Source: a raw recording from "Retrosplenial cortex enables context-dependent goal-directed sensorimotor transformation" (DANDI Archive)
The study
Thirsty head-fixed mice learn to lick for water within 1 s of a 3 ms deflection of one whisker, but only while one of two alternating background noises plays; licking after a tone is always rewarded. The authors image left dorsal cortex to study how context changes activity flow between sensation and movement.

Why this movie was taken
It is one excerpt of many task sessions, not chosen for what it shows. Awake male mouse RD056, GCaMP6f in layer 2/3 excitatory neurons (line inferred); brighter means more population calcium, but blood volume also alters brightness. Widefield through the skull; single cells are not resolved. One dF/F panel, each pixel's 25th percentile in the clip subtracted, -1.0% (black) to +3.8% (white); no haemodynamic or motion correction. Anterior right, lateral up, midline at the bottom; top right corner is outside the brain. 200 frames, 0-29.85 s, about 0.15 s each (15 raw frames averaged). Pixels 27.8 µm (unclear whether before the 2x enlargement). Brown noise, whisker rewarded. Whisker deflections at 2.9, 12.7 and 23.1 s; first licks about 3.4, 13.1 and 23.5 s, each with water. Other movements are not listed. Approximate positions (x from left, y from top, %): whisker S1 (36,42), whisker S2 (34,26), auditory (26,18), tongue/jaw S1 (61,41), tongue/jaw M1 (74,52), anterolateral motor (80,66), whisker M1/M2 (70,81), retrosplenial (43,90).

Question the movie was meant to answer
Does fluorescence across dorsal cortex change around whisker deflections and licking, where and when, and how similar are the three trials?

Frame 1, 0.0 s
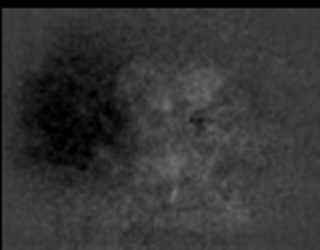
Excitatory neurons across the left dorsal cortex are in a quiet but uneven state, almost 3 s before the first whisker deflection. GCaMP6f reports their pooled calcium, probably from layer 2/3 cell bodies and the surrounding neuropil, so each region appears as a population average.

From other work, a brief whisker deflection reaches whisker S1 through brainstem and thalamus, with S2 and whisker motor cortex following within tens of milliseconds. Licking engages tongue/jaw sensory and motor areas. Here brown noise signals that the whisker touch is worth a lick, so the circuit should be ready to turn touch into movement. At 0.15 s per frame, the order of the fastest steps will be blurred.

Posterolateral cortex, probably centred on visual areas and reaching the edges of auditory cortex and whisker S1, lies below its own low reference level, near -1%. Central somatosensory cortex is slightly raised, in soft patches including one lateral to tongue/jaw S1, while frontal motor areas sit near baseline. This could reflect spontaneous activity, arousal or unlisted movement. Reduced population activity or a change in blood volume could each darken the posterior region, and the narrow streak toward the midline looks vascular. One frame cannot separate these.

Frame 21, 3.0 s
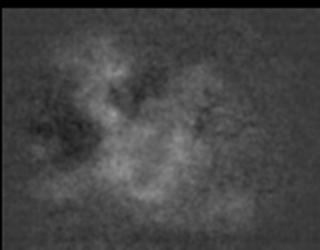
Whisker cortex receives this first touch while a burst in medial cortex is already dying down. Trunk/limb S1, probably with posterior parietal cortex, rose from about 2.5 s, reached roughly 2.3% at 2.7 s and had fallen to 1.4% by 3.0 s, perhaps a spontaneous, arousal- or movement-linked event. At 3.0 s, about 0.1 s after the deflection, two small foci stand out close to whisker S2 and whisker S1, each up by 0.7-0.9% in one frame while medial cortex falls. That opposite course fits thalamic input recruiting excitatory neurons there. The band joining the foci had been weakly raised between 2.4 and 2.7 s, however, so the pattern itself is not new.

The posterior low seen at the start largely faded by 1.1 s. Low patches then formed over whisker S1 and near S2, and gave way to the raised band between 2.0 and 2.5 s. Such quick regional shifts suggest changing population activity more than slow blood volume alone. Whisker M1/M2 is modestly raised, but was so before touch. Tongue/jaw M1 stays near baseline, with the lick still about 0.4 s away.

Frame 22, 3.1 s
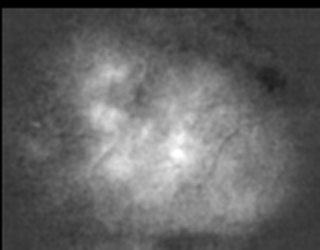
Within one frame, activity spreads from the whisker areas across most of sensorimotor cortex, about 0.2 s after touch and 0.3 s before the first lick. The steepest gain since just before touch is at whisker S1, about 2.6%, with S2 not far behind, as expected if touch were recruiting their neurons. Whisker M1/M2, tongue/jaw M1 and anterolateral motor cortex gain 1.2-1.4%, as expected if touch were being passed on to circuits that prepare licking.

Yet the strongest signal lies posteromedial to tongue/jaw S1, probably in forelimb S1, with another patch near trunk/posterior parietal cortex. Both were still raised from the 2.7 s burst, so their lead need not mean that touch drove them hardest; limb or postural movement probably adds. Fine vessel outlines sharpen at the same time, a sign of brain motion. In a GFP control mouse, which reports no calcium, a broad rise of 1-2% with sharp vessels but no separate whisker foci comes just as fast, so the diffuse part of this spread is uncertain. In another clip of this mouse, two touches without a lick gave only local rises, with little in motor cortex. Far posterior cortex and the lateral frontal margin stay low.

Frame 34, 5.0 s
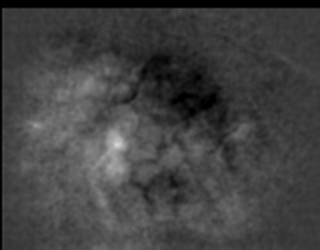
Sensorimotor cortex passes from touch into licking and reward, peaks a second time, then drops sharply. Around the first lick, by 3.5 s, whisker S1 is already fading and by 3.9 s it is near its reference level, as expected if the brief touch drive had ended, perhaps with inhibition following. Limb/trunk S1, tongue/jaw M1 and anterolateral motor cortex stay high. The patch near S2 is replaced by one over auditory cortex near 3.6 s, possibly responding to the water valve or licking sounds. A patch posterolateral to tongue/jaw S1 peaks near 4.1 s, fitting sensory feedback from tongue, jaw and water. At 4.4-4.7 s whisker S1 and S2 climb back to about 1.5% and trunk S1 to 2.8% with no second deflection, so whisking or body movement probably drives them too.

Between 4.7 and 5.0 s, the orofacial region falls towards -1% and limb cortex partly darkens, while a focus posteromedial to whisker S1 persists. A pause in licking could remove this drive. In two GFP control mice, however, orofacial and nearby limb cortex also falls 1.4-2.6% below reference 1-1.7 s after the first lick, so delayed blood-volume increase could produce much of it. The lateral frontal dark streak vanishes and vessel edges sharpen simultaneously, so brain motion probably contributes.

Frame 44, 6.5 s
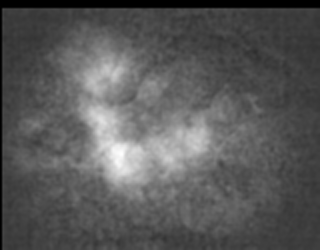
Orofacial cortex stays low for about 1 s after the lick-related activity, then recovers quickly. Tongue/jaw S1 and the cortex lateral to it are below -1% from 5.1 s, and the low spreads into tongue/jaw M1 and the edge of anterolateral motor cortex. It lasts to about 5.9 s and has mostly lifted one frame later. Vessel edges stay sharp throughout and soften as it lifts, so a shifted brain accompanies the low, although motion alone should draw edges rather than darken a whole field. GFP control mice show a comparable low after licking, so blood volume is a strong candidate. A pause in licking or local inhibition could add to it, and returning neuronal drive could explain the quick recovery.

Trunk/posterior parietal cortex does the opposite, brightening early in the trough, dimming around 5.7-5.9 s and rising again. By 6.5 s it joins activity near S2 and in probable limb S1, around a dimmer whisker S1 core, while whisker M1/M2 rises only slightly. This resembles the pattern at 3.1 s but without a whisker deflection, so unlisted movement, whisking or arousal may explain much of that earlier response too.

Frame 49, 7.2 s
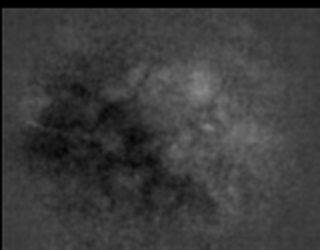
Sensorimotor cortex swings from high activity to a low with no whisker deflection, so much of this fluctuation is probably internally generated or tied to unlisted movement. After a peak near 6.6 s, activity fades near S2 and in probable limb S1, while the trunk/posterior parietal focus shifts slightly toward the midline and outlasts them. It then collapses between 6.9 and 7.2 s, losing 1.7% in the last frame alone. Whisker S1, parietal cortex and probable visual areas are now about 0.2-0.6% below reference.

So fast a fall suggests that excitatory neurons stopped firing together, letting GCaMP6f calcium decay, perhaps during a synchronized quiet phase; between licks, cortex in GFP control mice changes by no more than about 1% per frame, and more uniformly. Delayed blood-volume increase may add to it, but the low includes posterior cortex that was not strongly active. Tongue/jaw S1 and M1 stay weakly raised, near 0.9%, recreating the posterior-low, anterior-higher pattern of the opening. Whisker S1 can therefore fall into a trough without touch, so its fading at 3.9 s need not mean inhibition following touch.

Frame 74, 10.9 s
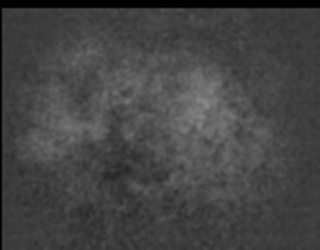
Cortex switches between regional activity and near-global quiet without any whisker deflection. The previous low first deepens to about -0.9% in whisker S1 and trunk cortex by 7.4-7.7 s. At 7.8 s, cells in and lateral to tongue/jaw S1, in tongue/jaw M1 and around auditory cortex are active together, while whisker S1 and probable limb S1 remain low. This pairing resembles the period after the first lick, so extra licking or other orofacial movement is a good guess, though none is listed. It has gone by 8.4 s, and at 8.6-8.7 s orofacial cortex falls to about -0.5%, while activity returns near S2 and in trunk/posterior parietal cortex, fading by 9.2 s. An orofacial low thus also occurs without a listed lick, if more shallowly.

By 9.8 s a much broader low spans whisker S1, S2, tongue/jaw S1 and parietal cortex, beyond the -1% display limit, with medial frontal cortex less affected. It has largely lifted by 10.4 s. Neurons probably fell silent together, with blood volume adding to the fall; the spared margins argue against uniform dimming. Vessel outlines after it suggest slight motion.

By 10.9 s, orofacial and probable visual areas are mildly raised, unlike the posterior low of the opening, so cortical state between trials varies.

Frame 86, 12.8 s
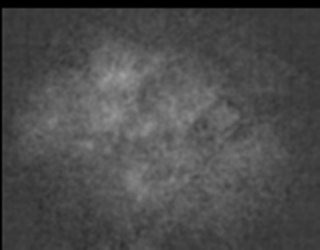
Whisker cortex meets the second touch just after a local lull. At 12.8 s, about 0.1 s after deflection, patches close to whisker S2 and S1 reach 1.1-1.3%, whereas at 12.4 s both areas were near 0.4-0.5% and a small patch at the edge of S1 formed a trough. This fits thalamic input recruiting excitatory neurons, although about half of the rise could have begun before the touch. Whisker S1 starts from a higher level than in trial 1, and there is no medial burst beforehand.

The pattern is not touch-specific: similar foci near S2 and S1 appeared at 11.4-11.6 s, perhaps from whisking, which weakens my reading of the paired foci at 3.0 s. Before touch, activity shifted from joint orofacial and posterior cortex (11.3 s) to whisker S1 (11.8 s), then centrally (12.2 s) and into tongue/jaw S1 and nearby cortex (12.4 s). That orofacial patch now fades as a weak trunk/posterior parietal focus appears. Tongue/jaw M1 is only modestly raised, 0.3 s before the lick.

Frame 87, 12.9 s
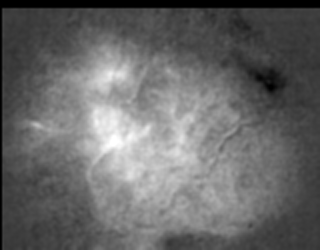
Within one frame, about 0.2 s after the second touch and 0.2 s before the lick, cortex moves from a weak local signal to broad sensorimotor activation. Excitatory neurons at and just medial to whisker S1 now give the strongest signal, with a separate peak near S2, as expected if thalamic and intracortical input were still recruiting them as GCaMP6f calcium builds up. Limb/trunk S1, whisker M1/M2 and tongue/jaw M1 also rise, while far posterior and lateral frontal cortex stay low.

The same abrupt spread comes at the same delay as in trial 1 but from a different starting state: whisker and orofacial cortex were higher, limb/trunk cortex lower. This strengthens the case that touch triggers it, directly or through the movement it prompts. The balance differs: trial 1 peaked in probable forelimb S1, after its earlier medial burst, this one in whisker cortex.

The broad part could be lick preparation, whisking or postural movement. Sharper vessel edges and a lateral frontal dark patch suggest brain motion, so the mouse has probably started moving before the lick, and the brightest fine detail along vessels is unreliable.

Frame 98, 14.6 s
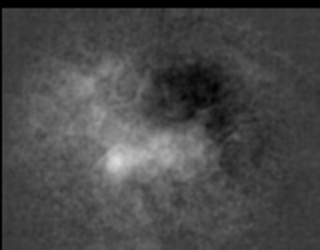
Touch-evoked activity passes into licking, and the aftermath largely repeats trial 1. Near the first lick, at 13.1-13.2 s, probable limb/trunk S1 reaches the display limit, increasingly toward forelimb S1, while the anterior edge of whisker S1 is relatively low. The peak has thus moved from whisker to limb cortex, the pattern of trial 1, as expected if limb or postural movement accompanies the lick. It drops steeply by 13.5 s to broad, moderate sensorimotor activity, and whisker S1 and trunk S1 then rise again to about 1.9% and 2.7% near 14.1-14.3 s, as they did about 1 s after the first lick in trial 1.

Orofacial cortex dims from 14.3 s. By 14.6 s tongue/jaw S1 and the cortex lateral to it lie well below reference, 1.5 s after the first lick, much as in trial 1, while trunk/posterior parietal and limb S1 stay active. Here the lateral frontal motion streak had faded before the trough formed, so motion is a weaker explanation. Delayed blood volume remains a strong one: GFP control mice show a low at this delay that is also deepest in anterior or forelimb cortex and spares other areas. Reduced licking drive or local inhibition remains plausible.

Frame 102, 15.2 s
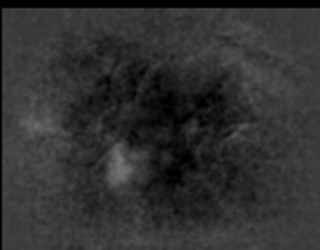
Sensorimotor cortex now drops out of its post-lick activity almost completely, about 2 s after the first lick. Activity near S2, in whisker S1 and in limb S1 holds until 14.7 s, then falls steeply within one frame. By 15.0 s the whisker areas join the orofacial low, and by 15.2 s limb S1 has followed, about 0.6% below reference. Only the trunk/posterior parietal focus survives, dimmer and shifted slightly toward the midline, while probable visual cortex rises faintly.

This sequence resembles the collapse at 6.9-7.2 s, where the same focus outlasted the rest, so cortex probably entered a shared quiet phase as excitatory drive stopped and calcium decayed. Trial 1's low stayed more orofacial, so the two aftermaths now diverge. Sharper vessels and frontal streaks at 15.0 s suggest a movement. Fluorescence in GFP control mice can fall about as fast after licking, so blood volume and motion probably share in this drop, although a surviving parietal focus beside a rising visual one fits regional neuronal activity better.

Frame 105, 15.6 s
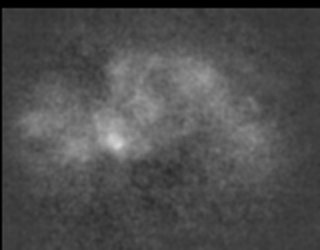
Cortex leaves the quiet phase within about 0.45 s, but region by region and with no whisker deflection. Probable visual cortex, already faintly raised, strengthens first, along with weak patches between whisker S1 and S2 at 15.3 s, while the trunk/posterior parietal focus fades. A separate focus then appears nearer the medial border of whisker S1. By 15.6 s it is the strongest site, and activity arcs from near S2 through the cortex lateral to tongue/jaw S1 into tongue/jaw M1.

So rapid a rise fits excitatory neurons resuming firing together better than slow blood volume, and vessel edges are now softer, making motion a weaker explanation. Orofacial cortex recovers roughly 2.2-2.5 s after the first lick, close to trial 1, perhaps because licking resumes; whisking or arousal could also contribute. Limb/trunk S1 stays low, so this resembles the joint orofacial-posterior state of 11.3 s more than the limb-dominated activity around the licks.

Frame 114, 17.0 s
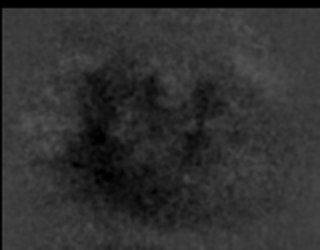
Cortex swings from near-global activity back into quiet within about 1 s, with no whisker deflection. By 15.9-16.1 s activity fills the gaps between the earlier patches, joining S2, whisker S1, orofacial cortex, tongue/jaw M1 and probable visual cortex, with whisker M1/M2 more weakly raised. Limb S1 rises too, but remains relatively low. Excitatory populations probably became active together, perhaps through arousal, whisking or renewed licking.

The shutdown then runs roughly from front to back. Cortex lateral to tongue/jaw S1 is a trough by 16.5 s, while auditory, visual and parietal areas are still active. By 16.8 s only a probable visual focus stands out, and by 17.0 s it has nearly faded, as the low deepens along the posterior edge of whisker S1 and into trunk/parietal cortex. This order argues against uniform dimming, though delayed blood volume may deepen the lows.

A similar rise and collapse came 3-4 s after trial 1's first lick, but there the trunk/parietal focus outlasted the rest, so the last active site is not fixed.

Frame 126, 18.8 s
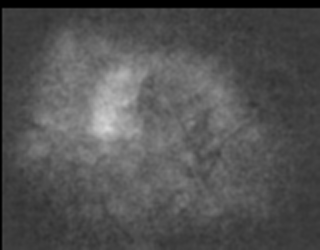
Cortex recovers from the quiet phase from back to front, then concentrates its activity in whisker cortex with no whisker deflection. Excitatory neurons in probable visual cortex rise first, by 17.6 s, while the region near S2 is still a trough. By 17.9 s whisker S1 and the cortex lateral to tongue/jaw S1 have joined. Visual cortex also led the recovery at 15.3 s, so this order has now occurred twice, perhaps as arousal returns.

At 18.5 s, separate foci occupy posterior whisker S1, the cortex lateral to tongue/jaw S1, and tongue/jaw M1, as might accompany orofacial movement. By 18.8 s the two anterior foci have softened, and a strong band runs from S2 through posterior whisker S1, ending sharply at its anterior side, possibly at a boundary within the whisker map or along a vessel. Whisking or self-contact could drive this band. Whisker S1 can evidently become strongly active without the deflection, so timing, rather than location or strength alone, must identify the touch response.

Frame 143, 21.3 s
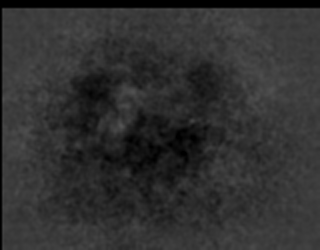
Without a whisker deflection, sensorimotor cortex runs through almost the same sequence as around the touches, then most of it falls quiet. At 18.9 s, one frame after the band in whisker S1 and S2, activity spreads across limb/trunk S1, tongue/jaw M1 and whisker M1/M2, with whisker S1 near 2.7%, and the lateral frontal dark streak appears. By 19.1 s the peak has moved to probable forelimb S1, which reaches the display limit and is still strong at 19.2 s while whisker S1 fades. Order, speed and strength match trial 2. Whisking or self-contact followed by limb or postural movement is a good guess, so the spread is not specific to the deflection, and movement may supply much of the earlier responses. Orofacial cortex stays at or above reference until 21.2 s, so the low that followed both listed licks by about 1.5 s is absent, fitting a link with licking.

By 20.1 s frontal activity has faded, while trunk/posterior parietal, visual and near-S2 foci are active. By 20.9 s activity centres on whisker S1 while medial limb cortex is lower.

By 21.3 s limb S1, the posterior border of whisker S1 and orofacial cortex lie about 0.3-0.8% below reference, with only a faint whisker S1 remnant. Excitatory drive probably stopped broadly, perhaps with delayed blood volume adding to it.

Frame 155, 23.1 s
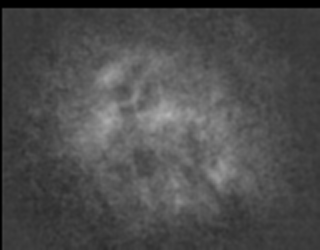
Sensorimotor cortex enters the third touch while already climbing out of quiet. The low spread and deepened until 21.9 s, reaching about -0.9% in forelimb S1, then broke first at a brief focus posterolateral to tongue/jaw S1 at 21.9-22.1 s, while limb cortex and the medial border of whisker S1 stayed dark. By 22.5 s probable visual and orofacial cortex had recovered around this still-dark centre, and at 22.8 s foci near S2, at the medial edge of whisker S1 and in medial cortex were active, clearly before the deflection.

At 23.1 s, the nominal touch time, activity is broad but moderate: near S2, in posterior whisker S1, between whisker S1 and tongue/jaw S1, and between tongue/jaw M1 and whisker M1/M2. Since a frame averages 0.15 s, it may include early touch responses, but broad spread came about 0.2 s after the earlier touches. Part of this rise is therefore probably spontaneous, or tied to whisking or movement. Like the burst at 18.9 s, it shows that widespread activity needs no touch. Trunk/posterior parietal cortex stays relatively low, and fine vessel lines suggest slight motion.

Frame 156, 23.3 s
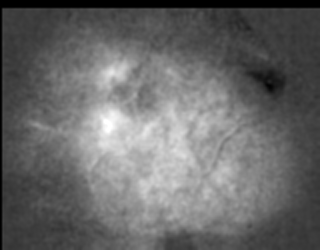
Within about one frame, excitatory neurons across most of sensorimotor cortex become active together, about 0.2 s after the third touch and 0.2 s before the lick. The sites near S2 and at posteromedial whisker S1, already raised at 23.1 s, give the strongest signal. Whisker S1 reaches the display limit, as expected if touch input were adding to the ongoing rise. Limb/trunk S1, whisker M1/M2 and tongue/jaw M1 brighten too, and the parietal low fills in, while far posterior cortex stays low.

This abrupt spread has now followed all three touches at a similar delay, from different starting states, which makes a chance match unlikely. The burst at 18.9 s looked much the same without a deflection, however. Touch is therefore probably one reliable trigger, directly or through the movement it prompts, but not a necessary one. The balance matches trial 2, with whisker cortex strongest, rather than the forelimb-weighted trial 1.

The lateral frontal dark patch and sharp vessel edges also recur from trial 2 and from 18.9 s, suggesting brain motion as the mouse begins to move. Touch-triggered movement and lick preparation therefore remain entangled in the medial and frontal part.

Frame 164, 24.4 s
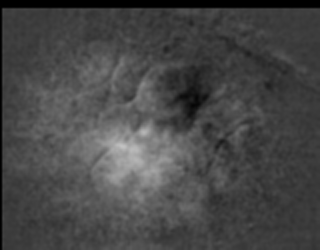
Third-trial activity passes from touch into licking and then into the orofacial low already seen twice. By 23.4 s, about the first lick, limb/trunk S1 reaches the display limit while the region near S2 loses its lead, again moving the peak from whisker to limb cortex, so limb or postural movement probably accompanies each lick. Forelimb S1 stays active longer than before: it is near 3.6% at 23.7 s, eases to 2.8%, climbs again to 3.5% at 24.2 s and falls only after that, perhaps because the limb movement continues or repeats. The cortex posterolateral to tongue/jaw S1 is strongest near 23.7 s, fitting feedback from tongue and water. A compact focus anteromedial to whisker S1 outlasts much of this.

Tongue/jaw M1 dims by 24.3 s, and at 24.4 s tongue/jaw S1 is well below reference while cortex medial to whisker S1, probably trunk/posterior parietal, stays active. The order is shared, but the low starts about 0.9 s after the first lick, not roughly 1.5 s, perhaps because licking paused sooner; lows in GFP control mice start across a similar range. The motion streak vanishes as this low deepens, as in trial 1, but anterior dimming began before that, so motion probably exaggerates rather than creates it.

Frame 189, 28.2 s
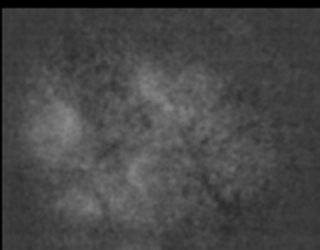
Third-trial cortex passes its low from orofacial to central areas, then returns to shifting regional activity with no whisker deflection. At 25.1 s, tongue/jaw S1 is deeply dark and tongue/jaw M1 and whisker M1/M2 have dimmed, while the trunk/parietal focus fades. By 25.4 s orofacial cortex is slightly above baseline, about 1.9 s after the first lick and somewhat sooner than in the earlier trials; by 25.6 s limb, medial whisker and parietal cortex have fallen to about -0.5 to -0.8%. The low thus reaches areas that were recently active, fitting lost excitatory drive plus delayed blood volume. Vessel edges soften as the orofacial low lifts, so motion may have exaggerated it.

By 26.4 s whisker S1 and orofacial cortex are active again while visual cortex is low. Separate foci, including one in medial limb/trunk cortex, follow at 27.0 s. Visual cortex strengthens only from about 27.5 s, so its earlier lead in recovery is not a rule. By 28.2 s activity is weaker and patchy, strongest in visual cortex, probably reflecting spontaneous, arousal- or movement-linked changes.

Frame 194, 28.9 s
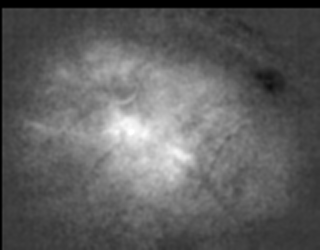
Sensorimotor cortex again produces nearly the whole touch-like sequence without a listed whisker deflection, as it did at 18.9 s. From the weak, patchy state at 28.7 s, excitatory neurons at posteromedial whisker S1 and near S2 rise sharply by 28.8 s. By 28.9 s activity fills the cortex between them and spreads through limb/trunk S1, with a second peak in probable forelimb S1, and more weakly into tongue/jaw M1 and whisker M1/M2.

The lateral frontal dark patch appears only at 28.9 s, so the whisker-area rise precedes this sign of brain motion, just as the whisker band at 18.8 s preceded the streak at 18.9 s. A self-generated whisker movement or contact, followed by limb or postural movement, is a good guess. A tone is unlikely, since no trial is listed here and auditory cortex does not lead.

Two bursts of this kind now show that abrupt whisker-to-sensorimotor spread is part of what this cortex does without the deflection. Its repeated timing after three touches still supports a touch contribution, but movement may drive much of its breadth and strength.

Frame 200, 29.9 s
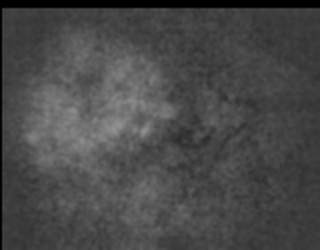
Cortex runs down from the unprompted burst over about 1 s, and activity moves backward. Posteromedial whisker S1 falls steeply by 29.1 s, while limb/trunk S1 and the cortex lateral to tongue/jaw S1 persist. The lateral frontal dark patch has already gone, so motion alone cannot explain this remaining activity. By 29.4 s orofacial cortex and a compact medial focus, probably trunk/limb S1, remain while probable visual and auditory areas rise. By 29.9 s moderate activity covers these posterior areas, whisker S1 and the S2 region, while cortex just medial to tongue/jaw S1 has come down only to its reference level.

Movement, perhaps including unlisted licking, could drive this sequence. No orofacial low has formed, but the clip ends about 0.9 s after the burst, before the later lows of trials 1 and 2 would have appeared, so its absence says little.

Across the clip, the three trials share a spread about 0.2 s after touch, a limb-weighted response near the lick and a later orofacial low. Their starting states and later recoveries vary, and the bursts at 18.9 s and here show that touch alone does not define the pattern.

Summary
In this mouse, each whisker touch is followed by a broad cortical response and a lick, while cortex also generates strong activity of its own. GFP-type controls and GCaMP6f differ in what they report: GCaMP6f follows pooled excitatory calcium. In earlier work, whisker deflection evoked focal responses in whisker S1 and S2, then widespread activity that largely correlated with movement (PMC8285666).

About 0.2 s after each touch (3.1, 12.9, 23.3 s), activity spread across whisker, limb/trunk and motor cortex. Trial 1 was strongest in probable forelimb S1, already active before touch; trials 2 and 3 in whisker cortex. Near the first licks, limb/trunk S1 was prominent, and orofacial cortex later fell low (about 5.0-5.9, 14.6-15.2, 24.4-25.2 s).

Between trials, regions rose and fell within fractions of a second. These regional changes were faster and more varied than in GFP control mice between licks, so they are probably largely neuronal. Touch-like spreads, moving from whisker to limb cortex, also occurred without a listed deflection at 18.8-19.2 s and 28.8-28.9 s. Movement or arousal probably drives much of this, with blood volume and brain motion adding to it.

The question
Partly. Fluorescence changed around all three touches and first licks. Whisker S1 and the S2 region rose at 3.0 and 12.8 s, and broad sensorimotor spread followed at 3.1, 12.9 and 23.3 s. Limb-weighted activity near the licks and later orofacial lows also recurred.

Timing was similar, but starting state, strongest region and recovery differed. A medial burst was fading before touch 1, and activity was rising before touch 3 (from 22.6-22.8 s). The 18.9 and 28.9 s bursts show that the spread is not touch-specific. In another clip of this mouse, two touches without a lick gave only local rises, whereas a touch with a lick gave the broad spread, so movement probably supplies much of it. In a GFP control mouse, a broad 1-2% rise came just as quickly, without separate whisker foci. The foci in whisker S1 and S2 are therefore the more secure calcium signal. Three rewarded trials, 0.15 s frames and uncorrected signals cannot separate touch from movement, resolve the order of areas or show an effect of context.

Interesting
1. Orofacial cortex fell below baseline about 0.9-1.5 s after each first lick, but not in the 2 s after the 18.9 s burst. Two GFP control mice showed comparable lows after licking, so blood volume or motion could account for much of this; paused licking or local inhibition could add. Shallower lows also came without a listed lick (8.7, 16.8 s). I am confident of the recurrence, but not of a neuronal cause. GFP changes can rival those of activity sensors in other work (PMC12119086). Lick-by-lick records, haemodynamic correction and electrophysiology would separate these.

2. Probable forelimb S1 was prominent around each lick and also at 19.1 and 28.9 s without a deflection, alongside a sign of brain motion. Each time but trial 1, whisker cortex led. Whisking, limb movement and licking may be parts of one wider action. I am moderately confident; whisker, paw and body video, motion correction and a limb-touch map would test it.

3. A trunk/posterior parietal focus outlasted neighbouring areas at 6.9 and 15.2 s, but visual cortex was last at 16.8 s. Cortex may enter quiet phases region by region, depending on arousal or posture. I am confident that the order varies, but not why. Longer recordings with pupil, whisker and body tracking, plus local electrophysiology, could show whether these are true neuronal silences.

